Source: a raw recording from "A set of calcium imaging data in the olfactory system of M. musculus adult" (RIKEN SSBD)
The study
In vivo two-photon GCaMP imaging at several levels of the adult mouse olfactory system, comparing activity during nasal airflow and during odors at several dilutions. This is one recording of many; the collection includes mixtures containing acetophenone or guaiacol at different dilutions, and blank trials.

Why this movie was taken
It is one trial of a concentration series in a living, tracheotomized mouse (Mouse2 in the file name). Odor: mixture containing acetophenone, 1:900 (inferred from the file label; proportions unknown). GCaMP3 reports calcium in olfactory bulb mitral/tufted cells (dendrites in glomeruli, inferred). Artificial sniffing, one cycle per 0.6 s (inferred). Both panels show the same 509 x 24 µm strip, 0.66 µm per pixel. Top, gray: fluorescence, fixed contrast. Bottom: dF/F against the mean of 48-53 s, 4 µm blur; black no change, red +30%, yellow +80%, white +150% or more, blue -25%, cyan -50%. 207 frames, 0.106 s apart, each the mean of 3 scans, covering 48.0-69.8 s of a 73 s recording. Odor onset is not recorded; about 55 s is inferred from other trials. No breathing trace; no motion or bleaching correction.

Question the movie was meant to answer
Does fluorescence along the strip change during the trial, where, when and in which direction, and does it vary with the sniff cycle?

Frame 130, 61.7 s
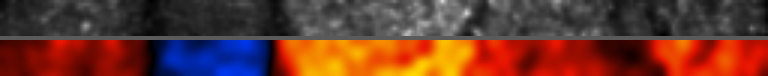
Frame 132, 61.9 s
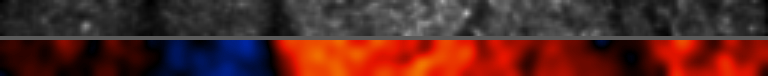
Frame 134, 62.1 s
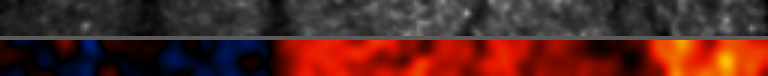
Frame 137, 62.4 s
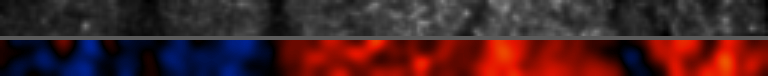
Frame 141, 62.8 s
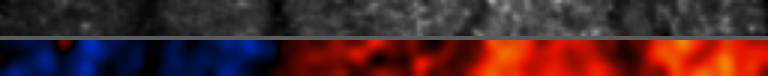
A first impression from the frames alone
The response collapses and then grows again over about 2 s. Frames and notes: tuft calcium in the fourth falls from about 100% crests to about 17% at 61.9 s, then climbs over successive sniffs to about 44% near 64 s before fading to about 15-20% by 68 s. The third decays almost monotonically and the first undershoots. Simple odor clearance predicts a falling response, so growth after collapse is unexplained. Inference: possibilities include a second odor component or metabolite desorbing slowly from mucosa, receptor neurons recovering from depolarization block or adaptation while residual odor remains, or waning lateral inhibition unmasking residual drive. It belongs to one trial and the odor time course was not measured.

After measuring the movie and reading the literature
A smell response stops, then grows back
In one mouse, one smell-processing unit in the brain quietened when an odor apparently ended and then became active again over about two seconds, clearly in three of four odor trials, weakly in the fourth and not in the single no-odor trial; the cause is untested.

Nothing here measures odor at the nose, receptor input or inhibition, and each condition is one trial in one mouse. What follows establishes a pattern and leaves its cause untested.

When the odor apparently ended, mitral/tufted calcium in the fourth glomerulus fell from about 160% to 38% above baseline, then climbed to 75% within about two seconds. Baseline never rose more than 6.5 points over such a span. Raw frames show it without sniff averaging (34-38%, then 64-87%), and the tissue texture holds still. Each frame is already a mean of three scans, about 0.1 s, too short to create a two-second climb. The excerpt ends at 69.8 s, so only the late tail is cut.

The first reader thought that it belonged to one trial. It is clear in three of four odor trials (38 to 75, 15 to 81 and 23 to 56%) and absent in the one blank. The most dilute acetophenone trial shows only a small hump, 37 to 49%, below the blank's own largest drift and absent with fixed windows. 

The regrowth peaks later in the sniff cycle than the odor response in all three clear trials, by 71-109 degrees; the blank shifts by 0 +- 7. Its sniff modulation is no larger than before odor, so a smooth calcium elevation carrying a shifted airflow rhythm is also possible.

Simple lingering of the same odor, my first choice, fares poorly. In the most dilute trial the third glomerulus responds 2.9 times as strongly as the fourth, so a weak remainder should show there first. Instead, in three of four odor trials it has fallen to 0.23-0.49 of the fourth at 64 s, and the odor-suppressed second glomerulus has recovered. A slow-clearing component driving the fourth, and perhaps the slowly fading fifth, plus a brief suppression fits somewhat better (about 35%), but both mixtures would need it. Adapted neighbours, recovery from block, and activity sustained within the bulb remain at about 20% each.

Guaiacol 1:300 differs: there the third glomerulus sinks from 300 to 152% during the presumed odor, reaches 94% and rebounds to 218%. Recovery from saturation or block suits that single case. It also rules out the third glomerulus as the sole brake on the fourth, since both regrow together.

The record does not discuss any of this; the likely source paper could not be read. The nearest paper opened, PMC3578271, reports OFF responses and rebound after inhibition, not collapse and regrowth of an excited glomerulus. An unopened 'odor afterimage' paper may already include it. I class this as a new case of a known kind.

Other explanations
1. Residual odor of unchanged composition, with G1 and G3 adapted or inhibited (about 20%). For: gain is larger at the stronger dilution in 2 of 2 mixture pairs (single trials). Against: G3/G4 ratio above; and the odor-suppressed G2 is back at or above baseline at 64 s in the trials where the odor clearly suppressed it (1, 12, 15%), as if odor had gone.
2. Recovery from depolarization block, saturation or adaptation (about 20%). For: in 1 of 4 odor trials (Gua 1:300) G3 falls from 300 to 152% during presumed odor, to 94% at 61.9 s, then regrows to 218%. Against for G4 in the main movie: plateau 164->160, no decline; also needs residual odor.
3. Bulb-intrinsic or feedback persistent activity, or waning inhibition (about 20%). For: sniff modulation in the regrowth is only baseline-sized (8-11 points), so a smooth slow elevation is possible. Against: no test; G3 is not the required inhibitor, because G4 regrows while G3 regrows in Gua 1:300.
4. Second pulse of whole odor (about 3%). Against: G1 and G3 do not regrow in the main movie. The blank need not test an odor-line leak.
5. Motion, focus, bleaching, light bleed, display, averaging (about 2%). Against: checks.

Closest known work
Nearest opened: PMC3578271 (passages read). Same: calcium rises at odor end in mouse bulb (OFF responses in 3% of responding juxtaglomerular cells and 2% of glomerular regions) and rebound firing in odor-inhibited cells. Differs: OFF responses or rebound after inhibition, not a strong ON response, collapse and second growth in one glomerulus's mitral/tufted dendrites with later sniff phase. That combination is what is left as possibly new.
PMC8059884 (passages read): glutamate onto mitral/tufted dendrites facilitates, adapts or returns slowly after odor, varying with concentration; no regrowth in passages read.
PMC6397952 (passages read): mitral/tufted cells signalling concentration decrements; spikes.
PMC3610170 (passages read): apparent offset responses from sniff bursts in awake mice; here the sniff period appears fixed.
PMC7335155 (passages read): antagonism in receptor neurons; no offset rebound in passages read.
Not openable: PMC3761593 (Patterson 2013), whose title, seen in a reference list, says odor representations 'persist as an odor afterimage'; it may already contain this. Matsumoto 2009, persistent mitral discharge: title only.

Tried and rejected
My first account (residual odor of the same mixture) was demoted by the G3/G4 test and by G2. Sniff-locking as proof of odor drive was dropped: regrowth sniff amplitude is baseline-sized, though its phase differs from baseline by 76-125 deg. The claim '4 of 4' was narrowed to 3 clear and 1 weak. A first trough window ending at 64 s put the trough on its edge for decaying traces and was replaced by local-minimum detection. Fixed-window maps show no rise in Acp 1:8100 (gains -12 to -1; only 6% of pixels rise), which speaks against that trial. Spatial match of rebound to odor response: r 0.61, 0.48, 0.76 in clear trials, -0.02 in Acp 1:8100; the left third is relatively stronger in the main rebound, so two dendrite populations are not excluded. The gap between G3 and G4 also rises by 27 points in the main movie, so some blur or out-of-focus signal is present.

